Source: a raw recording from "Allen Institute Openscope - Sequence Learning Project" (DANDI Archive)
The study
Head-fixed mice on a running wheel passively watched three 2 s natural movie clips (A, B, C) while four visual cortical areas were imaged by multi-plane two-photon microscopy, before, during and after training on the fixed order A-B-C. It asks whether cortical neurons come to predict a learned sequence, and whether any such prediction is common to several areas.

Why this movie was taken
One of many recordings; this excerpt was not chosen for its content. It is a random-order session after 3 training sessions, 25 min in. Awake male mouse 690567, 148 days, Cux2-CreERT2;Camk2a-tTA;Ai93(TITL-GCaMP6f); lateromedial visual cortex (LM), 265 µm deep. GCaMP6f in upper-layer excitatory neurons brightens when a cell fires. Left: fluorescence. Right: dF/F against each pixel's clip median, 0% black to +53% white; speckle is noise. Pixels 1.21 µm; 142 frames over 59.32 s (about 0.42 s each, 4 raw frames averaged), smoothed, motion-corrected by the authors. Stimuli change every 2 s from 0.8 s; grey screen at 2.8, 36.8, 42.8, 46.8, 48.8, 52.8, 58.8 s; B repeats from 4.8 to 16.8 s. Running (3 s means, cm/s): 3, 12, 23, then 20-56 from 9 to 45 s, 5 and 1 at 45-51 s, then 33-55. Slow signals sustained for most of the clip are hidden in dF/F.

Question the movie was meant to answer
Which cells, if any, change brightness, when, and is this related to the clips, the grey screen or running?

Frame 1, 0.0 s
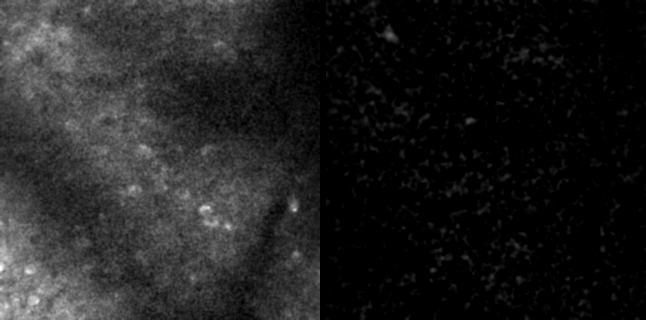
Excitatory neurons of the upper cortical layers in LM, a higher visual area fed largely by primary visual cortex, are being watched in an awake mouse. When one of these cells fires, calcium enters through voltage-gated channels and binds GCaMP6f. The indicator brightens quickly and then fades over several hundred milliseconds, so a 0.42 s frame blurs together the spikes of a short burst. A few somata show as small rings because GCaMP fills the cytoplasm but is largely excluded from the nucleus; the haze between them is probably dendrites, axons and out-of-focus cells. The broad dark bands are probably shadows of blood vessels lying above, which hide the neurons beneath them.

The experiment asks whether three sessions of training on A-B-C changed how these cells respond when the clips come in random order, with running as a competing influence on their gain.

At this moment the population is mostly quiet, with the mouse barely moving (about 3 cm/s). One compact, roughly cell-sized spot stands above its own baseline within the brighter neuropil between vessel shadows, and a second, fainter one lies nearer the centre. They are probably single active cells, but one frame cannot show what drives them. Bright ringed somata show no matching rise, so brightness alone does not mean firing.

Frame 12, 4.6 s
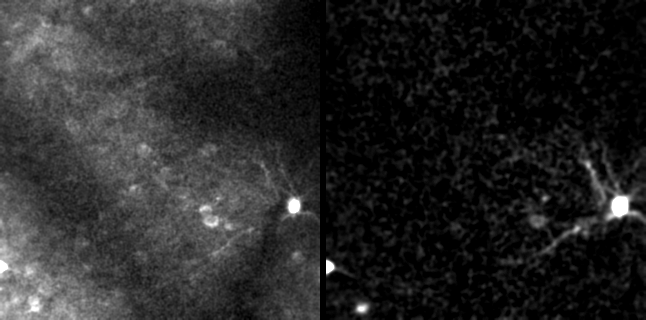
One excitatory neuron beside a vessel shadow has fired strongly, probably a burst, while the screen is still grey. It was only slightly above baseline at 3.8 s, but by 4.2 s its soma exceeds the dF/F scale and calcium outlines several dendrites for up to roughly 100 µm, and the branches are just as bright at 4.6 s. Spikes travelling back from the soma probably opened voltage-gated calcium channels along these branches, though synaptic input could contribute. B starts only at 4.8 s, so it did not start this burst; internal drive or a delayed response to grey is likelier.

Other cells took turns. The upper member of a central pair burst at 2.1 s, just over a second into A, filling dendrites about 30 µm long, and had lost about half its signal by 2.9 s. A neuron at the field's edge was active from 1.3 s, weakened, then brightened again. Another cell flashed at 2.9 s, the pair's lower member rose at 3.4 s, and a second cell near the edge neuron was strong from 3.8 to 4.6 s.

Five cells thus peaked or saturated one after another between 2.9 and 4.6 s, in grey. That allows a loose response to the clip's end, but most neurons stay quiet as running quickens, so neither grey nor running drives a broad response.

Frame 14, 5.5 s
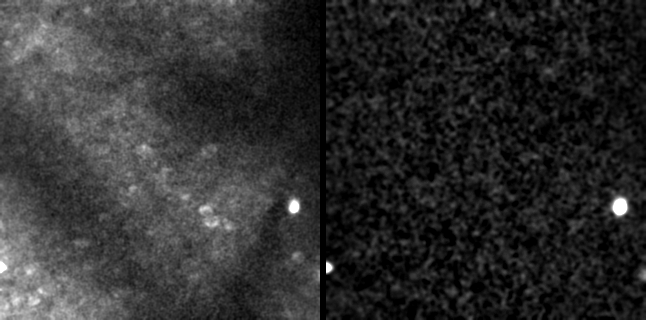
The strongly active neuron is clearing calcium from its dendrites faster than its soma falls back into range. The branches, equally bright at 4.2 and 4.6 s, are faint by 5.0 s and lost in noise by 5.5 s, while the soma stays above the dF/F scale. Thin dendrites have much membrane for their volume, so pumps and exchangers probably empty them quickly. Their signal also started smaller, and the saturated soma could be hiding either decay or further spikes.

This decay shows that the main burst ended around B's onset at 4.8 s. A strong response to B should have renewed the dendritic signal at 5.0 s, so the neuron fired in late grey and B added little; what drove it remains unknown.

The second cell near the opposite edge and the weakly raised central neuron also fade, while the edge neuron itself stays bright. One small site at the field's border rises at 5.5 s, possibly a cell responding to B. The whole field is also about 5% brighter, but by a similar amount in vessel shadows as in neuropil, which points to light from the screen rather than a broad response to B.

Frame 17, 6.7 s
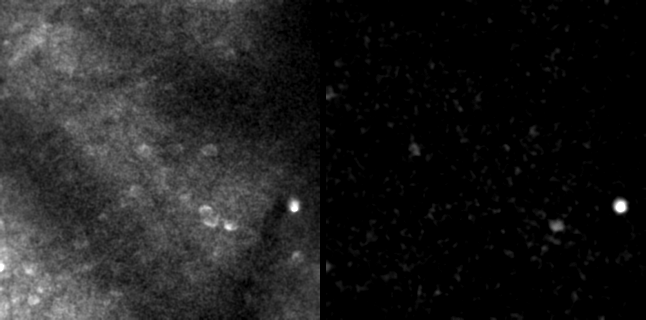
The strongly active neuron is now recovering at its soma too. Its saturated core shrinks steadily through 6.7 s and its dendrites do not light up again, so B has probably not evoked another large burst. Its soma is still beyond the dF/F scale about 2 s after the peak, longer than GCaMP6f usually takes to fade after a few spikes. The burst was probably very large, or sparse spikes are slowing the decline.

The bright edge neuron falls to a weak signal by 5.9 s and is nearly at baseline by 6.7 s, so its firing has stopped or dropped sharply while B is still playing. The border site fades by 6.3 s, a brief event.

One cell beside the central ringed pair brightens by about a quarter at 6.7 s, late in B. The pair's own somata do not change, so this is more likely firing than refocusing. The field dims in the same frame by a similar amount in vessel shadows and neuropil, probably because less screen light reaches the detector late in B. B's repeats will test whether this cell is tuned to B.

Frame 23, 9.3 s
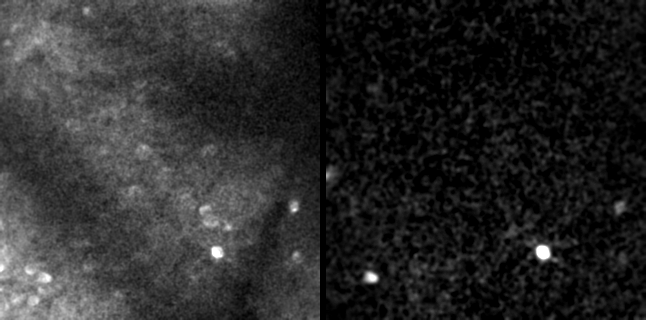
A new neuron just below the central ringed group begins firing as B starts its third showing. Barely visible at rest and silent at 8.4 s, it rises at 8.8 s and exceeds the dF/F scale by 9.3 s, a climb that suggests a burst continuing across frames. It did not respond like this at B's two earlier onsets, so B alone does not reliably drive it; sustained running or changing internal state may contribute. Another cell in the bright neuropil also lights up at 9.3 s.

The cell beside the ringed pair fades by 7.6 s, then weakly returns at 8.4 and 8.8 s, at the end of B and the changeover to its next showing. That fits tuning to B's later content. The paired somata stay flat, so a focal shift is unlikely, but the rises are small and come from only two showings. The field's dimming at 8.8 s again comes around the end of B and is probably falling screen light.

The first strongly active neuron has largely recovered without a second burst. Other cells brighten briefly in turn, keeping activity sparse despite faster running.

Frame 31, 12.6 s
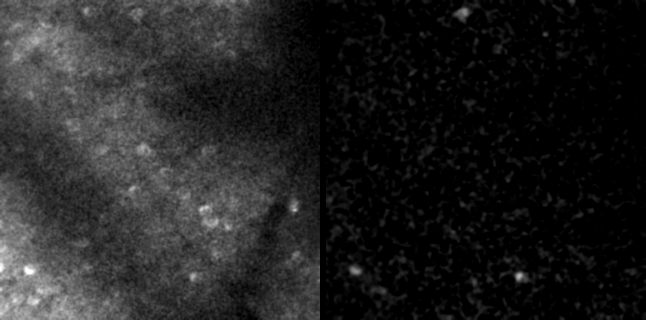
The neuron below the central ringed group now looks driven by B. Its calcium signal has started to fall by 9.7 s and is low by 10.5 s, reappears at 10.9 s just after B restarts, saturates again at 11.4 s and is nearly lost by 12.6 s. Two bursts about 2 s apart, each early in the clip, suggest tuning to B's opening content. Its silence in B's first two showings may mean that running raised its gain, as reported for V1 pyramidal cells (PMC5030095), or that repetition changed its drive.

The cell in the bright neuropil follows the same rhythm, returning more weakly at 11.4 s. Different neurons fire later in B: its close neighbour is strong from 11.8 s, about a second into the clip, and a cell below the ringed group joins at 12.2 and 12.6 s, so separate cells may represent successive parts of the clip. The cell beside the ringed pair shows no clear late rise here, weakening its proposed late-B tuning.

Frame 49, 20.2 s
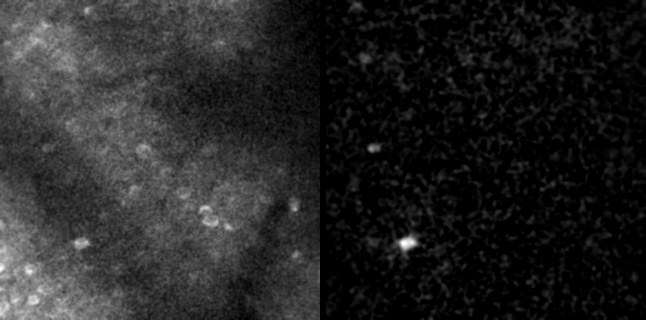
The neuron below the ringed group stops answering B. After large bursts in two showings it gives only a weak signal at 13.0-13.5 s, early in B's fifth showing, and none in the sixth. The cell in the bright neuropil fades in step, from about 56% at 9.3 s to 38% at 11.4 s and 21% at 13.5 s, at the same moment of the clip. Two cells shrinking together suggest adaptation to repetition, although drifting internal state could also silence them.

Activity shifts to other cells, several of which peak between 13.5 and 14.3 s. The close neighbour in the bright neuropil exceeds the dF/F scale at 13.9 s and stays high until 18.1 s, dipping at 15.1 s. GCaMP6f normally decays faster than that, so it probably kept firing past the end of B's run, arguing against strict late-B tuning.

Single cells then fire in turn: one at 16.8 s, the lower member of the central ringed pair at 17.2 s, a cell at a vessel shadow's border at 18.1 s, and two near the field's edge at 18.5 and 18.9 s. The first of those two was strong before the 18.8 s clip change, so it was not answering it. A neuron at another vessel shadow's border is faint at 18.9 s and strong by 20.2 s. Each is seen once in this interval, and fast running recruits no shared response.

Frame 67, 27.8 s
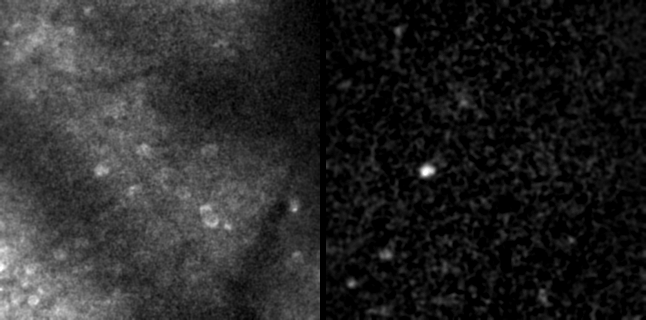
LM's excitatory neurons keep firing in turn, with no cell staying strong across this interval. The neuron at the vessel shadow's border goes quiet by 21.5 s, while the lower member of the central ringed pair peaks at 21.0 s, just after the 20.8 s clip change, and is nearly quiet by 22.7 s. Its dF/F forms a ring, as expected if calcium is reported from cytoplasm around an indicator-poor nucleus. The same cell also fired early in A at 17.2 s, so this was not a response to one clip's content.

A cell farther into the dark band is strong at 23.6 and 24.0 s, together with a moderate rise in the pair's upper member, and returns more weakly at 26.5 and 27.8 s. A cell in the bright neuropil fires at 25.2 s and is weakly active again at 27.8 s. These returns fall in different clips or phases, giving little support for a fixed response time.

Another neuron is moderately raised at 26.5 s, near the end of A, fades by 27.3 s, and then fires strongly at 27.8 s, a second into B. The strong firing therefore began within B and not before its 26.8 s onset; visual drive is possible, but internal drive cannot be excluded from one event. Sustained running still recruits no population-wide burst.

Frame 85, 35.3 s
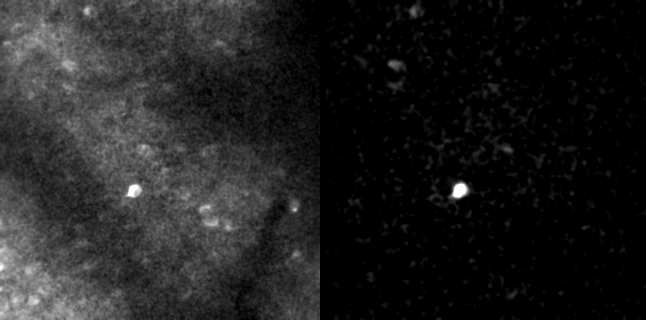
A few excitatory neurons fire strongly in turn, while most of LM stays quiet. The cell active at 27.8 s drops by 28.2 s, as three others peak, and is at baseline by 29.0 s, so it had stopped before the clip that began at 28.8 s. A cell at the field's edge is silent at 32.0 s, raised at 32.4 s, beyond the dF/F scale from 32.8 to 34.1 s, and weak by 35.3 s. At 33.2 s calcium also outlines several of its dendrites for tens of micrometres. Its rise began before the 32.8 s clip change, so the new clip did not start it, though the clip could have strengthened it. Its persistence suggests continued firing, or a very large burst clearing slowly.

A second neuron, visible at rest as a faint ring, is quiet at 34.1 s, moderately raised at 34.5 s and saturated at 35.3 s. Its rise too began before a clip change, at 34.8 s, so this is not a simple onset response, although the step at 35.3 s could include one. Two other cells flash together at 34.9 s, closer to that onset.

The field dims at 30.3, 31.6 and 34.1 s, probably with screen light in the darker parts of A and C, so it says nothing about firing; the faint patches at 30.3 s remain weak evidence.

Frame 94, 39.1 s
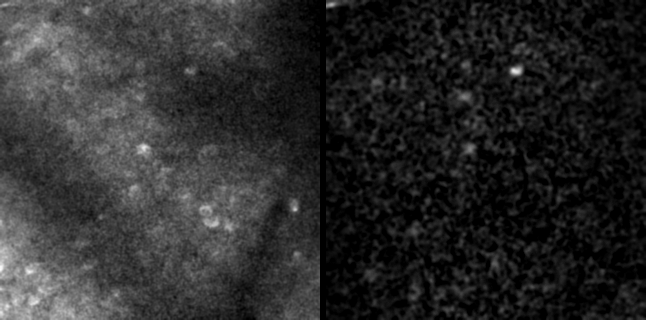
A neuron at the edge of a vessel shadow now fires around both ends of the grey period. It is silent at 36.6 s, strong at 37.0 s just after grey begins at 36.8 s, fades through 37.9 and 38.7 s, then brightens again at 39.1 s, soon after grey ends at 38.8 s. Two separate bursts could reflect sensitivity to abrupt changes in light or contrast, but the cell was silent at both ends of the earlier grey period (2.8 and 4.8 s), so the pairing may be chance. Two other cells flash at 37.4 s, about half a second into grey.

The neuron saturated at 35.3 s declines through 36.2 s and is weak by 36.6 s. It does not brighten again in its clip, as expected for a burst clearing slowly.

At 39.1 s two cells toward the centre rise faintly. The whole field also brightens, by a similar amount in vessel shadows and in neuropil, so this is more likely screen light from B than population activity. Grey itself recruits few cells during continued fast running.

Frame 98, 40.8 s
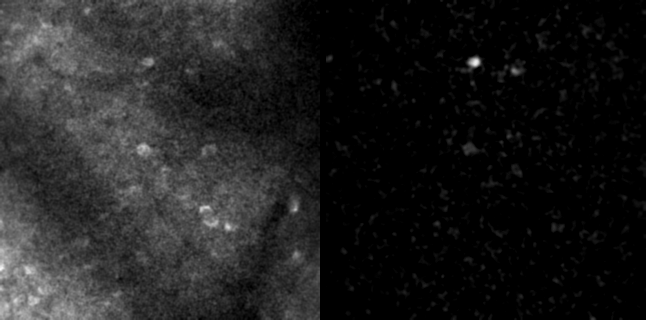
Three excitatory neurons fire within the same clip, with partly different timing, giving LM its clearest small cluster of activity since the grey period. The central neuron, already faint at 39.1 s, and a cell at the field's edge within a dark band both climb through 39.5 s, peak at 40.0 s and have mostly faded by 40.4-40.8 s, which fits brief firing in the clip's first half. A third, near the vessel shadow, is faint at 39.5 s, beyond the dF/F scale at 40.0 and 40.4 s, and still strong at 40.8 s, so it fired later or longer. Shared visual drive is plausible because all three follow the 38.8 s onset of B, but earlier showings of B drew no such response from them, so tuning is doubtful.

The neuron at the vessel shadow's edge falls to a weak signal without firing strongly again, consistent with a transient response to grey's end.

The field dims from 40.4 s, as it does late in other showings of B, probably with screen light. The central cell drops to about a quarter of its peak in the same frame, far more than that dimming, so its decline is real, while the third neuron stays bright throughout.

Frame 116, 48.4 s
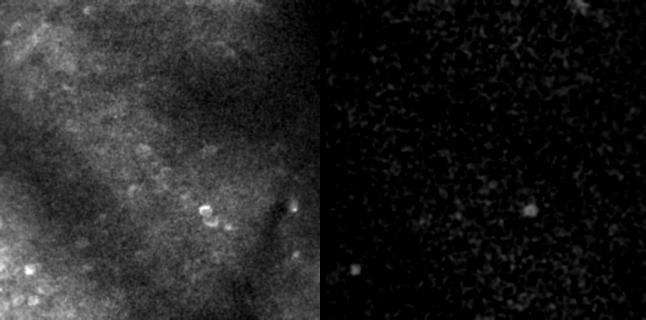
LM stays sparsely active as the mouse stops running, so a few excitatory neurons still fire without fast locomotion. The cluster in the 38.8 s clip does not persist: its longest-lasting member is weak by 42.1 s. One neuron in the lower neuropil then fires strongly at 42.5 s, late in C, and decays into the grey that starts at 42.8 s, falling to a small signal by 43.3 s, so grey did not evoke it. Grey itself draws only a weak cell at 44.2 s, and no clear cell is active at 44.6 s.

After C starts at 44.8 s, the edge neuron that saturated at 32.8-34.1 s bursts again. It jumps beyond the dF/F scale at 45.4 s as calcium outlines its dendrites, remains saturated at 45.9 s and is weak by 47.1 s. The surrounding rise is therefore largely its own dendritic arbor. Both bursts overlap C's opening, but the first began just before C and the cell was silent in C at 28.8 and 40.8 s, so tuning to C is only a possibility.

At 48.4 s, well into grey, the upper member of the central ringed pair and a cell in the bright neuropil fire moderately, both having risen since about 48.0 s. The pair's lower member does not change, so refocusing is an unlikely cause. With no clip playing, internal drive or a delayed response to grey is plausible.

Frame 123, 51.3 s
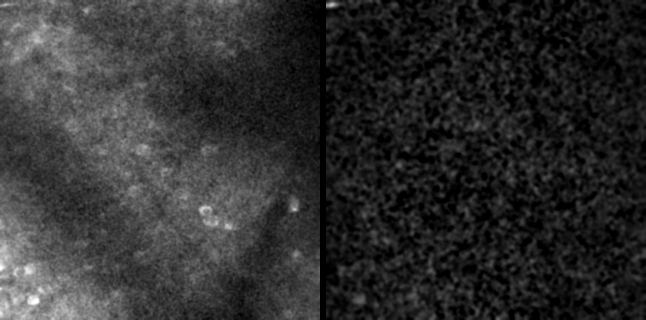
An excitatory neuron in the bright neuropil bursts with no clip playing and the mouse almost still, so neither changing clip content nor running is needed to recruit strong firing in LM. Grey lasts from 46.8 to 50.8 s. The cell's calcium climbs from about 48.0 s, exceeds the dF/F scale by 49.2 and 49.6 s, and is nearly gone by 50.5 s. That stepwise climb suggests spikes spread over more than a second, and the quick loss suggests firing stopped soon after 49.6 s. The upper member of the central ringed pair fades by 49.2 s, so those two cells did not stay active together.

At 50.1 s, while the first cell is still raised, two close neighbours fire together with it: one saturates and outlasts the others, staying strong at 50.5 s, and the second lasts a single frame. This small local cluster peaks before the clip at 50.8 s and is almost gone by 51.3 s, so it was not answering that onset. Shared internal drive is likelier, and anticipation cannot be tested from one event.

At 51.3 s dF/F rises faintly and evenly across the field, vessel shadows included, half a second into B. Screen light explains this better than a shared response to B or to resumed running.

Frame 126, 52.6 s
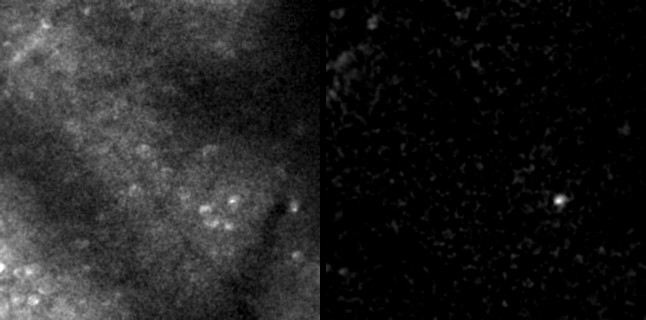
One excitatory neuron beside the central ringed pair fires abruptly late in the clip. It is barely raised at 52.2 s and near the top of the dF/F scale by 52.6 s, with its soma newly visible in raw fluorescence. Neighbouring ringed somata barely change in that frame, so simple refocusing is an unlikely cause. The clip's late content or internal drive could have triggered it. Grey starts at 52.8 s, so a response to grey is less likely unless the averaged frame extends past that time.

Earlier, at 51.7 s, several scattered cells brighten together about a second into the clip. This could be a small shared response to the clip or to resumed running, but most are faint rings that vanish by 52.2 s, and they sit on a field brightened by screen light. A cell in the bright neuropil is the best candidate for real firing: it is strong at 51.7 s, weaker at 52.2 s and gone by 52.6 s, as expected for clearing calcium. It is the neighbour that flashed for one frame at 50.1 s, so it fires both in grey and in B.

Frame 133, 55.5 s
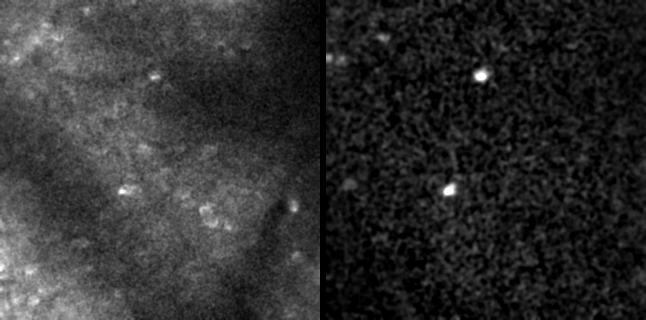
LM is largely silent through the grey period, then two excitatory neurons fire in quick succession after B starts at 54.8 s. The cell active at 52.6 s is almost undetectable by 53.0 s, a brief event with no sustained response to grey, and no clear cell fires in the frames from 53.0 to 54.7 s despite running.

A neuron at a vessel shadow's border exceeds the dF/F scale at 55.1 s, within about 0.3 s of onset, and shrinks slightly by 55.5 s. A second, beside a ringed soma, goes from silent to saturated at 55.5 s, with a faint thin process that is probably a calcium-filled dendrite. Their order fits responses to successive clip moments. But neither fired like this in B's earlier showings, and the first also fired in A at 18.1 s, so fixed tuning to B is unlikely.

The field also brightens at 55.5 s, as it did at 39.1 and 51.3 s, each time early in B. The added light is similar in vessel shadows and neuropil, so screen light is a better explanation than shared visual input to LM.

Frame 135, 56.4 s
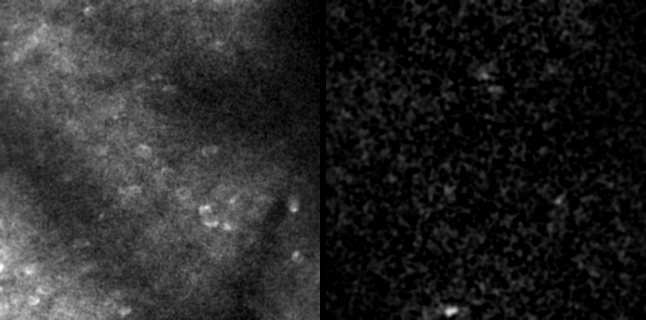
Both excitatory neurons that fired after the 54.8 s clip onset have stopped, and another takes over later in the same clip. The cell at the vessel shadow's border and the one beside the ringed soma are saturated at 55.5 s, fall within or nearly within range by 56.0 s and are close to baseline by 56.4 s. The latter's thin process is already lost at 56.0 s. This quick clearance fits brief bursts with little further firing, unlike the strong early neuron, whose soma stayed saturated for more than 3 s.

A neuron at the field's edge is barely raised at 56.0 s and strong by 56.4 s, about 1.6 s into the clip. It could be tuned to later content, but internal drive is equally possible from one showing.

The field as a whole darkens at 56.4 s, as in the later part of B's other showings, so this is probably falling screen light and not an onset response ending. It is far smaller than the somatic decays, which are therefore real.

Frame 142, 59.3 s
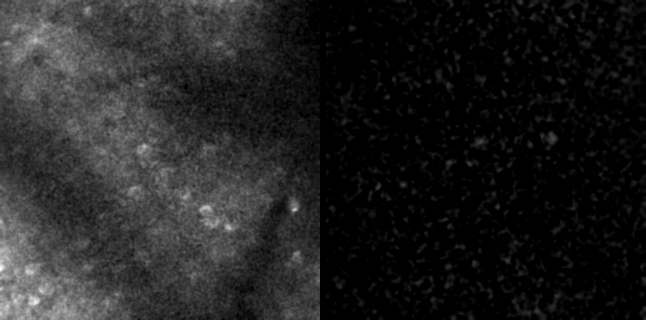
Two excitatory neurons fire strongly in succession after C starts at 56.8 s. One at a vessel shadow's border is undetectable at 56.8 s, exceeds the dF/F scale at 57.2 s with its soma newly visible in raw fluorescence, and is nearly lost by 58.1 s, as expected for a brief burst. A second, nearer the centre, saturates at 57.6 s and fades as quickly. Both have fired before in other clips, the first in B at 40.0 s and the second as A began at 16.8 s, so neither follows one clip. Two neighbours of the first, moderately active at 56.8 s, are already fading at 57.2 s, and the edge neuron is down to a weak signal. Two other cells rise moderately late in the clip at 58.5 s and vanish by 58.9 s.

Grey from 58.8 s recruits only faint sites despite running. The faint field-wide rise at 57.2 s comes early in C and probably reflects screen light.

Over the minute, LM activity stayed sparse and passed from cell to cell, at roughly one clear event per second whether the mouse ran or not and in grey as in clips. No soma answered a clip on most of its showings, and nothing here demonstrates sequence prediction.

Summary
Upper-layer excitatory neurons in LM combine visual input with internal state, including running-related signals. Spikes admit calcium, which GCaMP6f reports as quick brightening and slower fading. Throughout the minute, single cells fired in turn against a mostly quiet population. One central cell burst at 2.1 s in A. A neuron beside a vessel shadow burst in late grey, filling its dendrites at 4.2-4.6 s; these cleared by 5.5 s while its soma stayed saturated to about 8 s. During B's repeats, a neuron below the central ringed group burst at 9.3 and 11.4 s, weakly at 13.0-13.5 s, then stopped, and a cell in the bright neuropil shrank in step. Other cells took over, including a close neighbour active from 13.9 to 18.1 s. An edge neuron filled its dendrites at 33.2 and again at 45.4 s. A cluster of three fired at 40.0 s, and single cells at 35.3 and 42.5 s. Firing continued while the mouse was nearly still, with three close neighbours active together at 50.1 s. Brief bursts at 55.1-55.5, 56.4, 57.2 and 57.6 s gave way to near silence in grey by 59.3 s.

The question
Partly answered. Individual cells clearly brighten, as at 2.1, 4.2, 9.3, 11.4, 33.2, 35.3, 40.0, 42.5, 45.4, 49.2-50.1, 55.5 and 57.2 s, but what drives them is not settled. Some bursts follow clip changes (45.4, 55.1-55.5, 57.2 s), while others that seem to do so began just before them (32.4, 34.5 s). Two cells respond at the same early phase of two or three consecutive B showings, with declining size, yet no soma answers a clip on most showings, and several fire in different clips. Grey does not prevent strong firing (4.2, 49.2-50.1 s). Running is not required: clear events come at about one per second when running and slightly fewer when slow; a gain effect remains possible. The whole field does follow the clips, brighter by 3-5% early in most B showings and dimmer at its end. That change adds about equally to vessel shadows and bright tissue and recurs in V1 of the same mouse at rest and in another mouse, so it is most likely stray screen light, not neuronal activity. A small neuropil response hidden beneath it cannot be excluded, and sequence prediction cannot be judged from one minute.

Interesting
1. The neuron below the ringed group and a bright-neuropil cell answered consecutive B showings at the same phase, shrinking together (about 95, 82 and 20%; 56, 38 and 21%). Adaptation to repetition could explain this, though drifting state or chance is possible among dozens of cells. Confidence is low. Many B repeats, sorted by repeat number, running speed and pupil size, would test it.

2. Close neighbours in the bright neuropil sometimes fired apart (9.3 versus 13.9 s) and sometimes together: three were active at 50.1 s in grey, with the mouse still. Shared internal input could bind them and different visual inputs separate them. The joint event is visible; its cause is speculative. Session-long correlations against shuffled data, in grey and in clips separately, could distinguish these.

3. The 4.2 s burst spread calcium along dendrites without visible clip content changing, and an edge neuron did so twice around C's opening. This could reflect back-propagating spikes, possibly with dendritic spikes. Dendritic calcium is likely, its mechanism uncertain. Faster imaging of soma and branches together, with voltage recording, would show where spikes began.

